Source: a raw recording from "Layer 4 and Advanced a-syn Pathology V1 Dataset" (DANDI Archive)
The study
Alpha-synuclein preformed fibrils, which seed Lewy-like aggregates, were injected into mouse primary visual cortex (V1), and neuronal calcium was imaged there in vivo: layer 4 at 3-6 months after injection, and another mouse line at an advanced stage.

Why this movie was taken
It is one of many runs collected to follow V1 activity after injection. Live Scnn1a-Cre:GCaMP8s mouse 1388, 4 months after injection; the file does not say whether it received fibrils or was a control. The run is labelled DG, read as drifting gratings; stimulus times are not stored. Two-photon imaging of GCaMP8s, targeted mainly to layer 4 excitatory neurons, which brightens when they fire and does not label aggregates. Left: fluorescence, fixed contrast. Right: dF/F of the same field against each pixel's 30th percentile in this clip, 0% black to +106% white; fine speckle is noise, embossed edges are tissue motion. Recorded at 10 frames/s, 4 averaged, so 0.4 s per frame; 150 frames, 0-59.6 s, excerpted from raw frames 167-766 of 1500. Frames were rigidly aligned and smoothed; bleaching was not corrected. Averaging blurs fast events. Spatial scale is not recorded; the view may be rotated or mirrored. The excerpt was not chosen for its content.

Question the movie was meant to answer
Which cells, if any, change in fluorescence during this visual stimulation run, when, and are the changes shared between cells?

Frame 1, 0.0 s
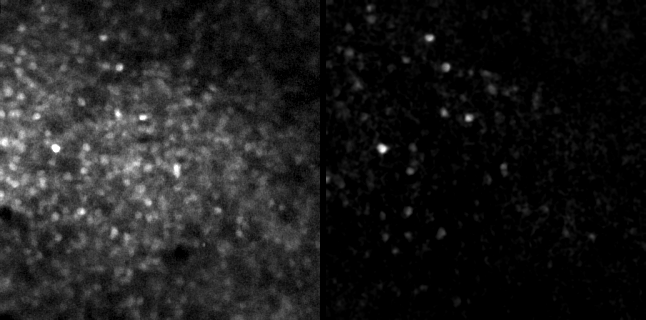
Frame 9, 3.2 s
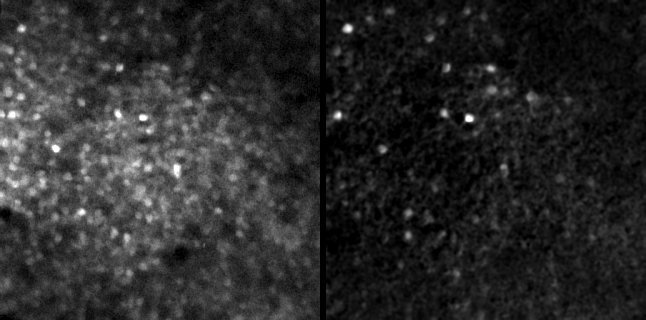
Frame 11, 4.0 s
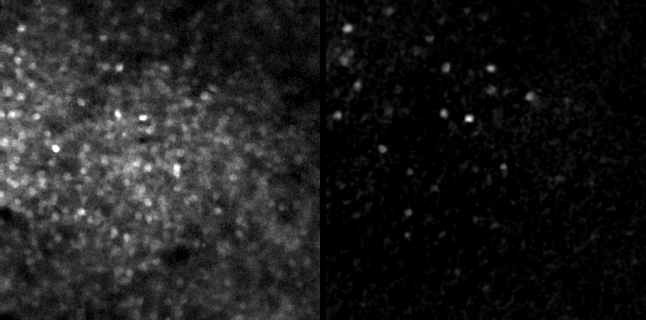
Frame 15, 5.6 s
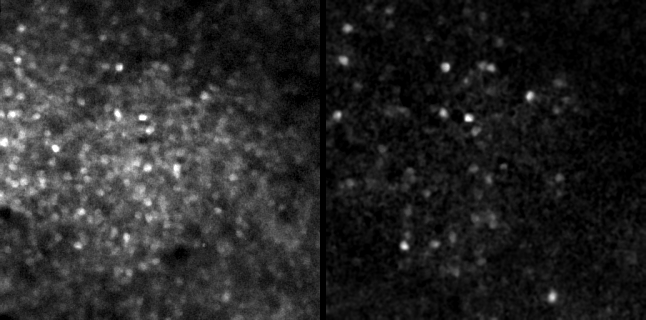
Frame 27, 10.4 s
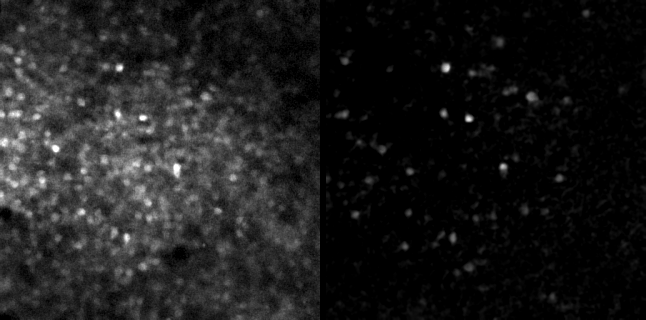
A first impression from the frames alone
Active sets alternate in roughly 15 s blocks and partly recur, as an A-B-A'-B' order. Seen: collective changes cluster near 16, 31-35 and 45-46 s. Some identifiable somata follow the alternation. A central soma to the upper left of the dark gap is active at 0-10 s and again at 35-45 s, and one of its neighbours is active at 18-27 s and again at 46-59.6 s. From the earlier analysis: 0-15 s resembles 35-44 s only weakly, and 17-31 s resembles the end. Established: blocks of differently tuned gratings can do this, but so can ensemble states without a stimulus. Inference: the network may be moving between two preferred ensembles. The summary's point that a spontaneous run also switches sets makes an internal or behavioural cause worth testing. Only about four blocks are visible, so both the regularity and the alternation could be chance.

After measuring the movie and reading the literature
Cell groups turn over slowly; alternation unproven
In one minute of mouse visual cortex imaging, 69 of 247 measured cells were strongly active in changing sets, but neither sharp switches nor an A-B-A-B repetition stood out from what slow shared signals give by chance, and a similar slow turnover occurred in the same field in a run labelled spontaneous.

The tests the alternation needs came out negative. Neither the sharpness of the changes nor their A-B-A'-B' order exceeds surrogates that keep slow shared signals. With four blocks power is low, so alternation is unproven rather than disproved. Stimulus, gaze, pupil, running and depth tests cannot be run.

What is seen is a slow turnover of active layer 4 cells. Of 247 measured somata, 69 are strongly active and 33 of these hold a bout of at least 8 s. Population change peaks near 16.4, 31.2 and 46.0 s, blurring to four peaks with a shorter window. The two equal intervals were matched by 1% of surrogates, an uncorrected result on two intervals. Of 96 modulated cells, 26 alternate, but 41 are active only in the third or only in the fourth block. Detrending changes which blocks resemble each other.

Firing is the likelier source. Modulated cells have more fast variance when on, and only 9.7% of 349 anatomical cells change by more than 20%. Off-soma texture nevertheless follows the same course, so focus drift remains a partial rival. Rigid alignment, four-frame averaging and contrast clipping should not create opposite changes in neighbouring somata, but averaging hides fast events. The display baseline could colour the right panel; I measured the left panel. A 60 s excerpt can make slow random turnover look like alternating blocks, and that is the reading the surrogates favour. A 4.0 s rhythm equals ten movie frames, so compression was considered; its absence from the spontaneous clip and its alignment to recording time in four of five clips argue against that.

The rhythm is found in 9-39% of cells in five of five DG clips and in 1% in the spontaneous clip. I infer a stimulus cycle near 4 s. The same-field spontaneous run shows similar bouts (46 of 97 strong cells), more shared strong cells than expected (37 against 18.8) and weakly conserved pair correlations (r about 0.2), although block means hardly match. Long bouts are rare in this mouse's other field (2 of 19) and variable elsewhere, so no general layer 4 claim follows.

My explanation is ongoing activity over a faster visual response, cause untested. Separable evoked and ongoing factors in mouse visual cortex are known (PMC7728401); what is left is one field's example. The record does not report it and no source paper was found. Injection status is unknown, so nothing bears on pathology.

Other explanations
Rival 1, roughly 15 s blocks of different gratings: for, two equal 14.8 s intervals. Against, a 4.0 s rhythm in the DG clips, gradual staggered change (third-change step quartiles 44.4-48.4 s), similar turnover in the spontaneous run. About 12%.
Rival 2, slow stimulus order such as eight 4 s gratings (32 s): for, lag maximum at 32.0 s. Against, not above surrogate in the main clip, and fast-response similarity at 16 and 32 s not above surrogate in any clip. About 8%.
Rival 3, slow focus drift: for, off-soma texture tracks the cell pattern in both same-field runs, block texture correlations fall to 0.967 against an odd/even ceiling of 0.99, and gradual change fits drift. Against, of 349 anatomical cells only 9.7% change by >20%, kurtosis 23; two vessel gaps keep contrast (0.39-0.41, 0.54-0.56), though a third landmark was unstable and uninformative; texture-change axes of the two runs do not match (r=0.03); on-state variance excess. No depth stack exists, so this test cannot be completed. About 15% as a main contributor.
Rival 4, a regular two-state internal alternation: for, 26/96 alternating cells. Against, all mode-level surrogate tests and 41/96 late-only cells. About 5%.
Rival 5, fibril pathology: cannot be tested, injection unknown.

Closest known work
Nearest: PMC7728401 (passages opened): in calcium imaging including mouse visual cortex, separates stimulus-evoked activity from a few ongoing latent factors targeting largely non-overlapping cells. Same: evoked and shared ongoing activity coexist. Differs: not a fibril study, and the 4 s and 8-15 s scales here are not taken from it. What remains new is only a possible layer 4 example with long bouts in one field.
PMC8376248 (passages opened): layer 2/3 visual cortex ensembles in spontaneous and evoked runs, partly stable. Same: partial re-use across runs. Differs: layer, weeks.
PMC5766587 (passages opened): anti-correlated networks at slow timescales. Differs: isolated somatosensory cortex, electrodes.
PMC8643497 (passages opened): striatal fibrils raise activity and whisking-related correlation in layer 2/3 somatosensory cortex; no set switching in the passages read.
PMC7318612 (abstract only): z-motion artefacts. PMC8853659 (abstract only): arousal effects differ between population components.

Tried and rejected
Duplicates, saturation, lateral motion and bleaching: not the cause. Neuropil coefficients 0, 0.9, 1.2 and global-mean removal: no change; detrending rearranges the pairs. Independent-cell shifts: rejected as too liberal. ABAB scan in six clips: none above surrogate. Surrogate test of switch sharpness, added on recheck: negative, all six clips p=0.87-1.00. Block-mean reuse in the spontaneous run: weak; pairwise structure is weakly conserved, which replaces my earlier statement that there was no sharing. Fixed stimulus order from fast responses: unsupported; one isolated lag (11.6 s) in one clip. Earlier claim that slow structure is present in all clips: withdrawn, autocorrelation falls below 1/e at 1.2 s in rec_16239200 against 4.0 s here. Gaze literature: search limit reached.

